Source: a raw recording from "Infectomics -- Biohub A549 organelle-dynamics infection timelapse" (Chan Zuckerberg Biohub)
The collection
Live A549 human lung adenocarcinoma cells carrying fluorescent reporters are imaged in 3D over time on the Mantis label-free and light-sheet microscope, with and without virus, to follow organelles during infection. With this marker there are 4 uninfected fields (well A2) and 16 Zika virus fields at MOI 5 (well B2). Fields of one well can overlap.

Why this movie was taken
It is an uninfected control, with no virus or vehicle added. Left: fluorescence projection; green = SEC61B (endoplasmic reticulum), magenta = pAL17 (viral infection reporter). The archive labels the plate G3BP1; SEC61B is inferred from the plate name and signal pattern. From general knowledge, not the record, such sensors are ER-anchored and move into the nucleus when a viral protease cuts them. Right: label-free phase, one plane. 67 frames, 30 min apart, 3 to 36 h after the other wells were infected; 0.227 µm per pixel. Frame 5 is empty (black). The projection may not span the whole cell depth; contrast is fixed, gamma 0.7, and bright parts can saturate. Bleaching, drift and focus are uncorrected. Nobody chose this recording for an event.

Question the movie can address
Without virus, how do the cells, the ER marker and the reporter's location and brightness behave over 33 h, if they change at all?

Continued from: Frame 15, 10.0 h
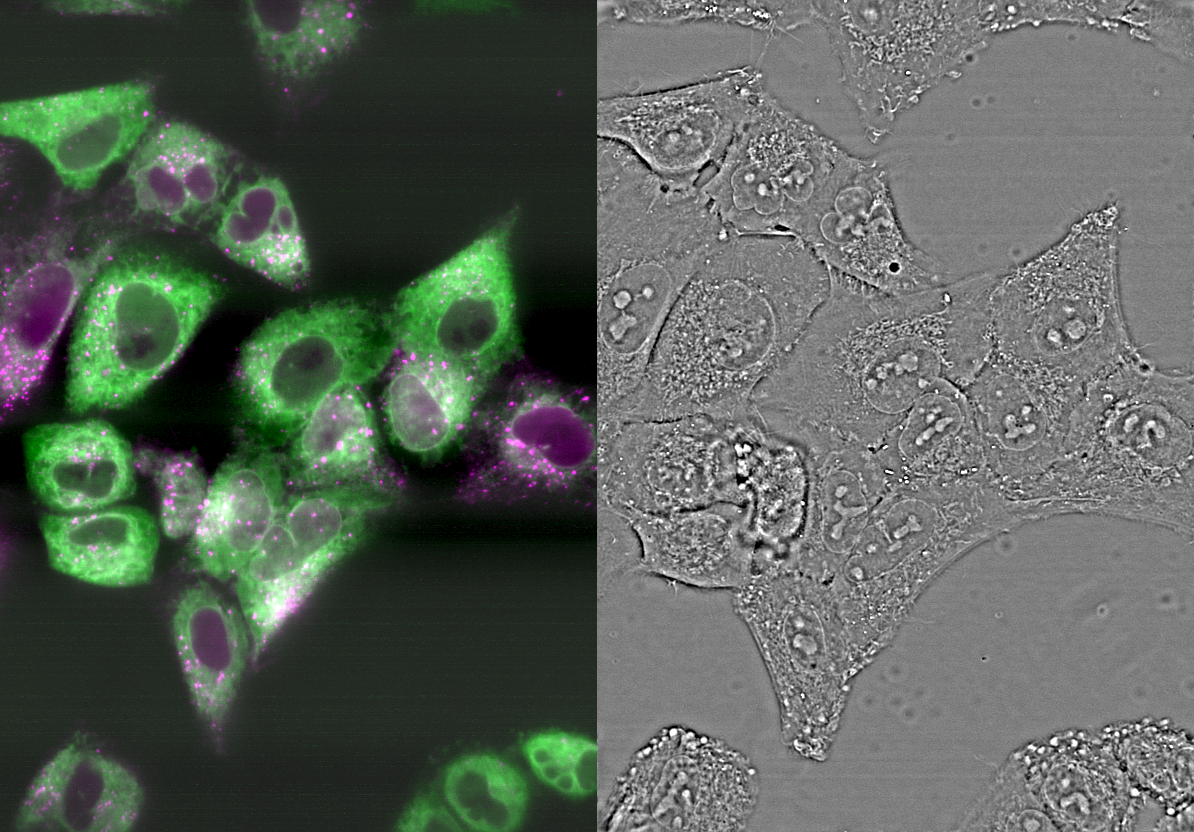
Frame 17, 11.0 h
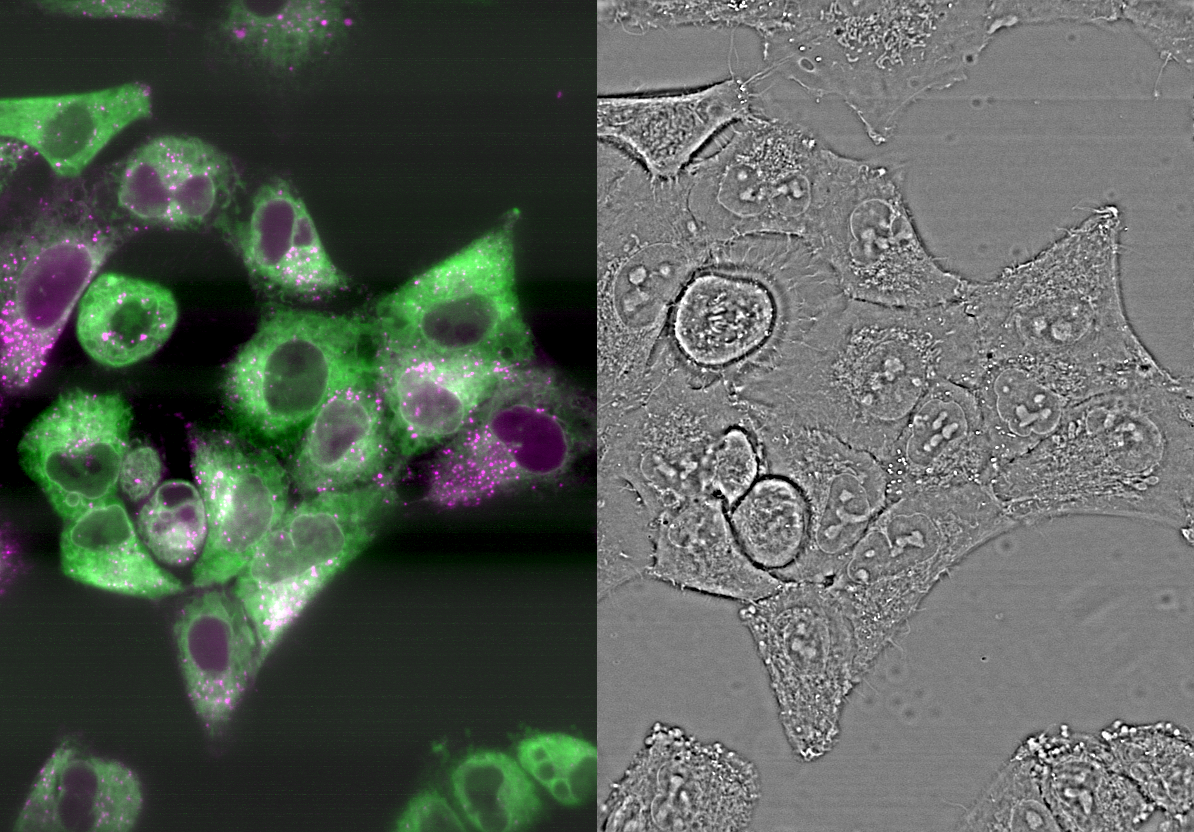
A third cell has entered mitosis, the large one above the newest daughters. At 10.0 h SEC61B still rimmed its nucleus, whose nucleoli were already indistinct. By 10.5 h the rim had become bright, folded ER sheets, and the cell was pulling in. It is now round on long radial retraction fibres, with ER encircling a central space. Its reporter puncta border that space, as in the second mitotic cell, probably because the spindle excludes or gathers these organelles.

The first mitotic cell has stopped blebbing violently and resolved into two smooth, rounded bodies of unequal size. The larger holds several SEC61B-bounded compartments, some containing reporter; the smaller shows no clear nucleus. This favours a fragmented nucleus after slippage or grossly unequal cytokinesis, but dying fragments or vacuoles remain possible, since neither body has respread.

The second cell's daughters flatten normally, with a small SEC61B ring beside the upper nucleus, possibly a micronucleus. The upper-left cell retracts its margins while keeping its nuclear rim, perhaps preparing to divide.

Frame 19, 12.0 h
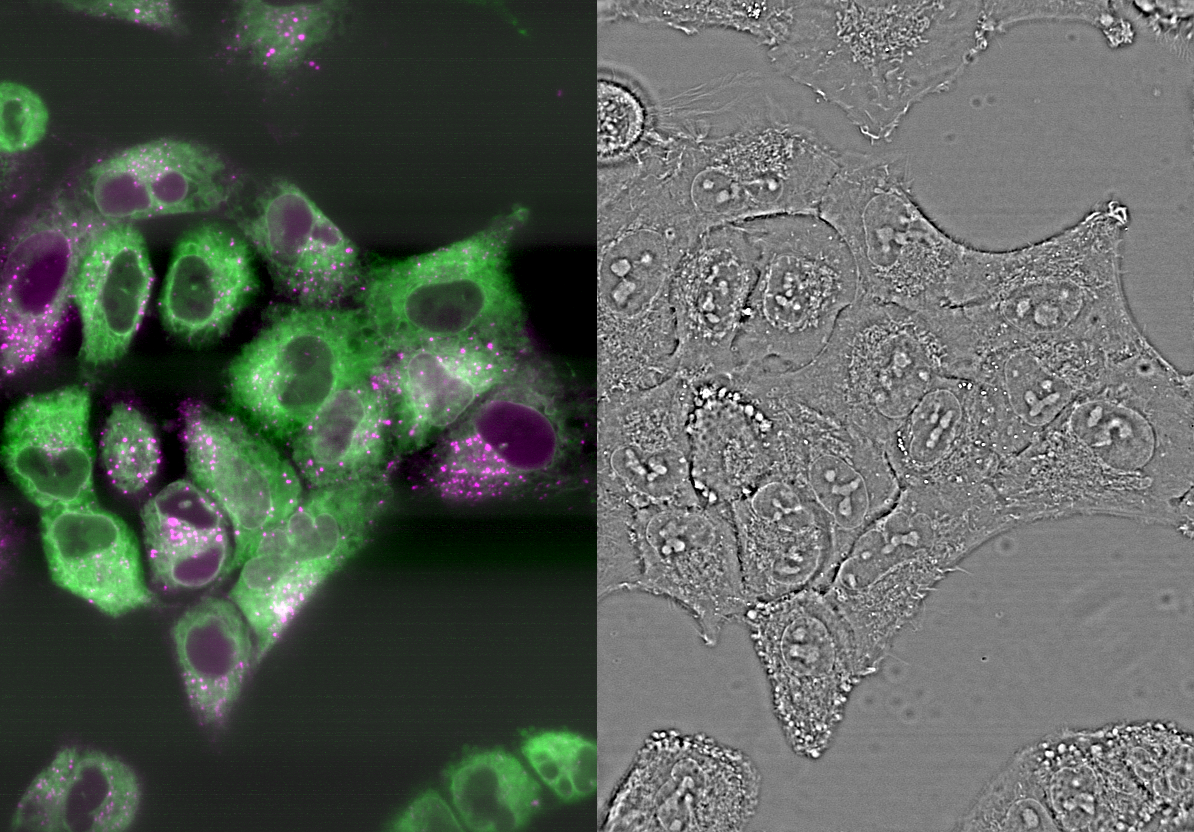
The third mitotic cell has divided cleanly, passing from a round cell to two spread daughters within 30 minutes. At 11.5 h SEC61B enclosed two rounded compartments in each daughter, but by 12.0 h each has one larger oval nucleus with nucleoli. These were probably lobes of a re-forming nucleus that smoothed as chromatin decondensed and nuclear import resumed. The double profiles in the first division's daughters persist, so there they are not just a brief stage of exit. Both new nuclei largely exclude reporter, again arguing that open mitosis alone does not load it.

The first mitotic cell's larger body has now flattened, with SEC61B-rimmed, reporter-containing compartments and nucleoli in phase. It has therefore returned to interphase with abnormal nuclei, making immediate death unlikely. A punctum positive for both SEC61B and reporter lies within the upper compartment, perhaps membrane caught as the envelope re-formed. The smaller body also spread, then became beaded at its margin; lacking a clear nucleus, it may be a cytoplast from grossly unequal cleavage.

The upper-left cell rounded by 11.5 h and stands on retraction fibres, with ER surrounding a central space, so it is probably the fourth to enter mitosis.

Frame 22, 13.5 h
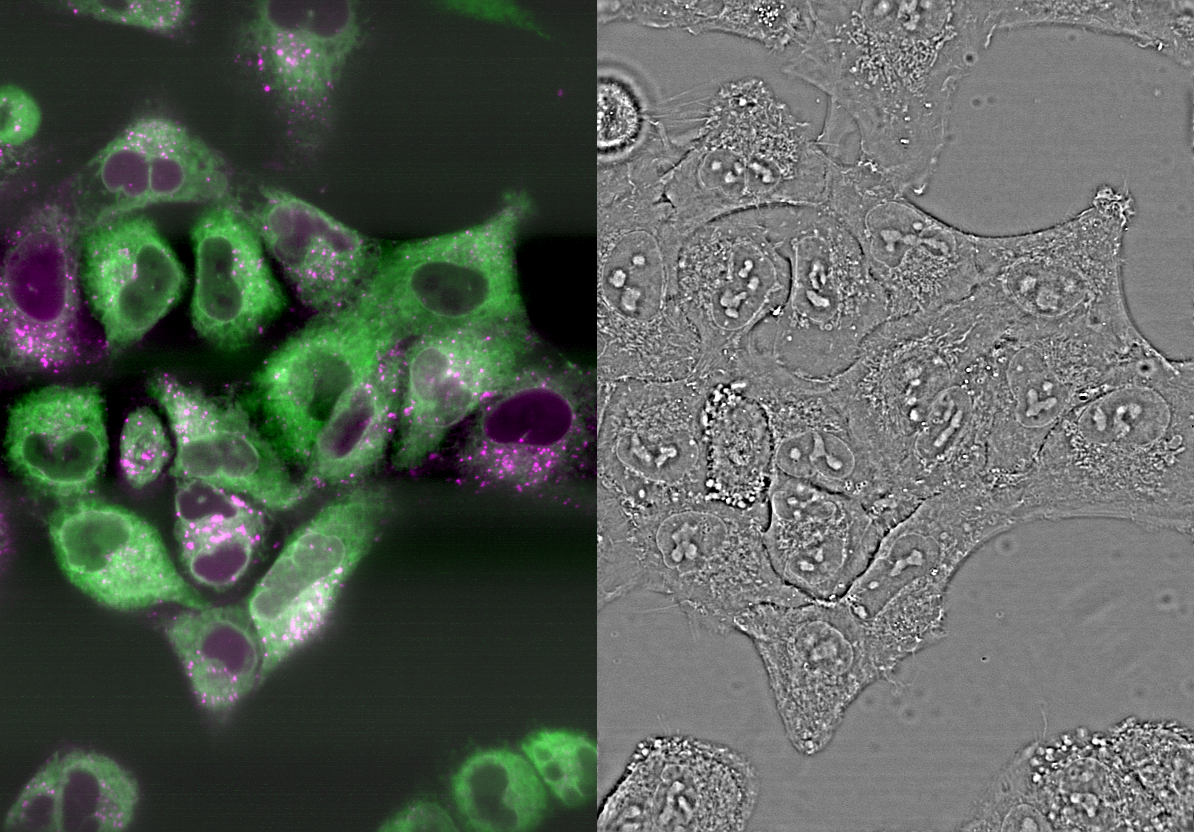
The first mitotic cell's two products are diverging. The larger has settled into interphase with two main SEC61B-rimmed nuclei, and its reporter puncta crowd between them. Both nuclei hold diffuse reporter, so a pool like the one that dispersed at envelope breakdown can return without virus. The smaller product still shows no nucleus and draws in to a narrow body with a densely beaded margin. This supports an anucleate cytoplast, probably losing adhesion, but it retains ER and puncta and has not burst.

The third cell's daughters keep spreading. Reporter puncta now gather in the left daughter's newly indented nucleus, fitting recovery of a Golgi or lysosome cluster around the centrosome.

At the upper edge, one first-division daughter pushes a broad protrusion into open substrate, its puncta on that side of its still paired nuclei, while a cell above extends down to meet the island. The tapered cell loses its beading and broadens. The upper-left cell remains round after 2 h, with no division visible.

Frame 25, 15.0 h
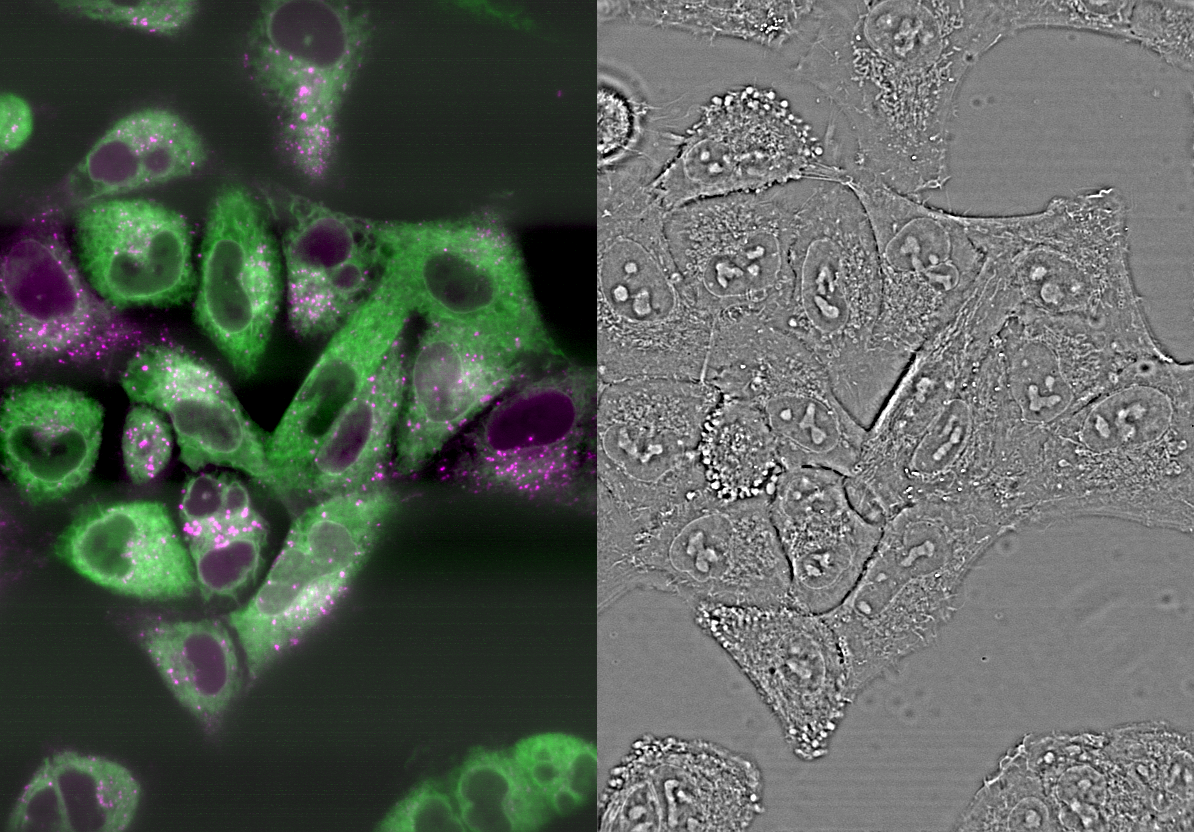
Cells in the island's centre pull apart, and the shape of at least one nucleus follows. A strongly SEC61B-positive cell stretches from broad to spindle-shaped, its nucleus narrowing along the same axis while a sharp-edged gap opens beside it. Actomyosin tension probably deforms the nucleus through the cytoskeleton, though neither is labelled. The upper first-division daughter loses its broad protrusion and becomes densely beaded, as does the tapered cell, so spreading remains reversible.

In the other first-division daughter, a small SEC61B-rimmed body now separates clearly from the main nucleus, favouring a micronucleus over a deep lobe. The upper nucleus of the large abnormal-division product also resolves into two or more compartments, through remodelling or rotation into view. Its nucleus-poor sibling rounds further but keeps ER and puncta, so it has not lysed.

The upper-left cell is still round after 3.5 hours without visible division, its central ER-free space now hidden; delayed mitosis remains likely. Diffuse nuclear reporter stays in the same cells, showing no progressive redistribution.

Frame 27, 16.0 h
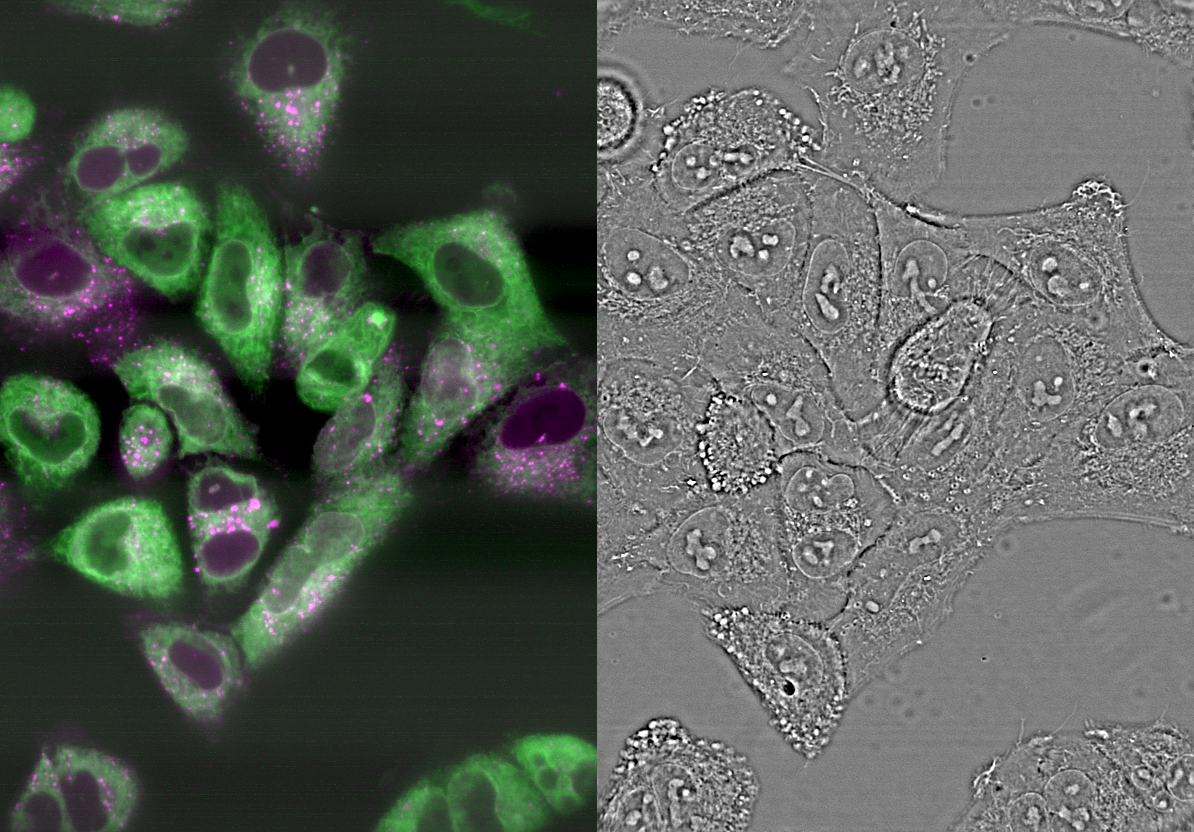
The strongly SEC61B-positive cell in the island's centre has entered mitosis, the fifth to do so if the upper-left round cell counts. At 15.5 h it was still a long spindle with a SEC61B-outlined nucleus; by 16.0 h it has contracted to an oval on radial retraction fibres, its ER folded into curved sheets around a central space. The elongation I attributed to tissue tension at 15.0 h was therefore probably partly premitotic withdrawal. A compact SEC61B-bright spot at one end may be stacked ER membrane.

In the large abnormal-division product, the upper compartments now look like one indented nucleus, favouring connected lobes over separate nuclei. The small body in one first-division daughter is no longer resolved, so micronucleus is less certain. Its sister lost its beads by 15.5 h and regained them by 16.0 h, so this edge state switches within half an hour. The upper-left cell stays round after 4.5 hours, without division. Nuclear reporter shows no general rise.

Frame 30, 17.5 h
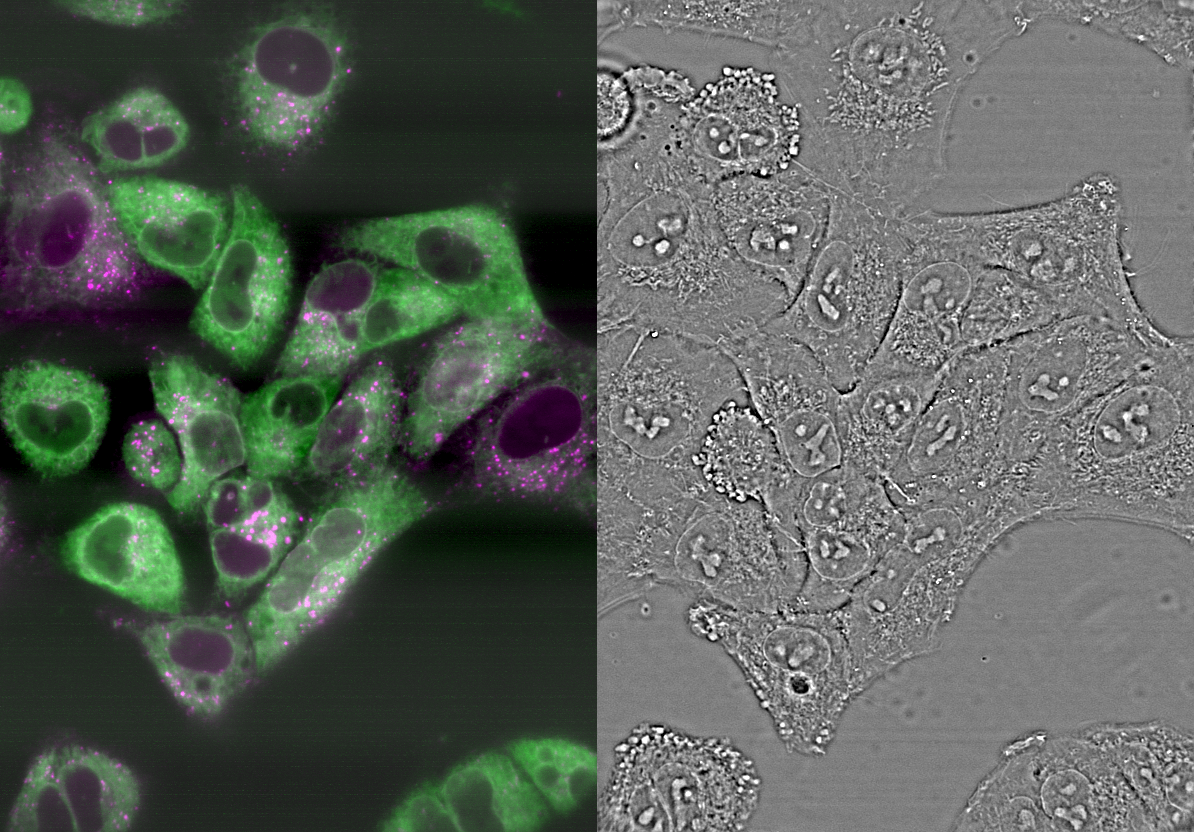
The fifth mitotic cell has divided, going from a closed, interphase-like spindle at 15.5 h to two daughters by 16.5 h, so the whole passage took no more than about an hour. The daughters separated along the oval's long axis with blebbing edges, then flattened by 17.0 h. By 17.5 h SEC61B rims a nucleus in each, and nucleoli are distinct in the lower one, whose spreading closes the central gap. The compact ER spot vanished during division, so it was probably a transient mitotic membrane stack. Neither nucleus gains obvious reporter.

In the neighbouring first-division daughter, a small SEC61B-rimmed, reporter-containing body reappears beside the main nucleus, restoring support for a micronucleus that 16.0 h merely failed to resolve. The abnormal product's upper nucleus deepens its cleft until it looks paired, fitting connected lobes that remodel or rotate. Its nucleus-poor sibling persists, beaded but unlysed.

The upper-left round cell has now gone 6 hours without dividing, making ordinary mitosis unlikely; prolonged arrest or loss of adhesion remain possible.

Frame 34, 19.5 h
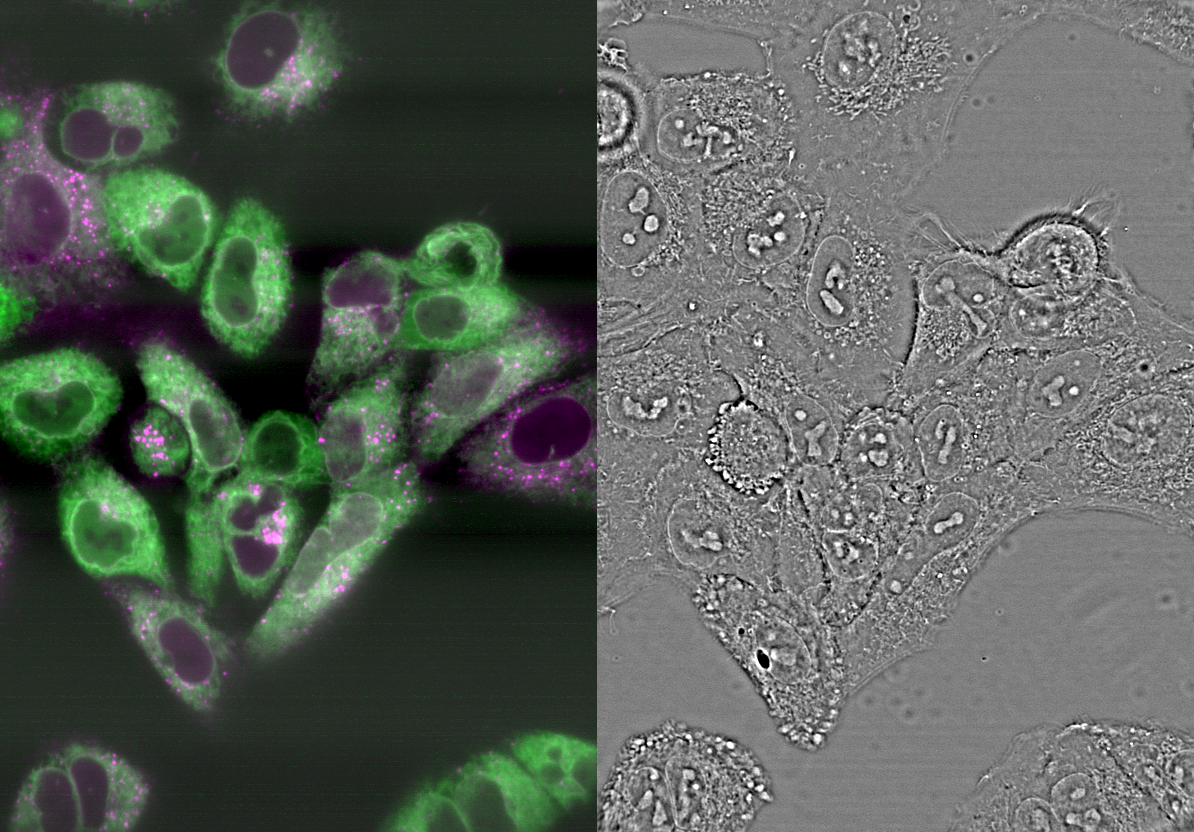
The broad cell at the island's upper-right corner has entered mitosis. Its nucleoli faded by 18.5 h, and at 19.0 h SEC61B-marked membrane indented one side of its nucleus, perhaps through centrosome-linked forces that help tear the envelope. By 19.5 h it is round on retraction fibres, with curved ER sheets around a central space and no clear nuclear rim.

The fifth cell's lower daughter extends SEC61B-rich cytoplasm across the abnormal-division product. The product's upper nucleus seems squeezed aside, vanishes from view at 19.0 h and returns lobed at 19.5 h, so some of its apparent remodelling reflects overlap. Its nucleus-poor sibling elongates, then rounds again, still intact.

An ER-excluding vacuole in the tapered cell shrinks, probably a macropinosome being processed. The first-division daughter with paired nuclei smooths its beaded edge, while the other keeps its reporter-containing small body, strengthening the micronucleus reading. Nuclear reporter shows no general rise. The upper-left cell remains round after 8 hours.

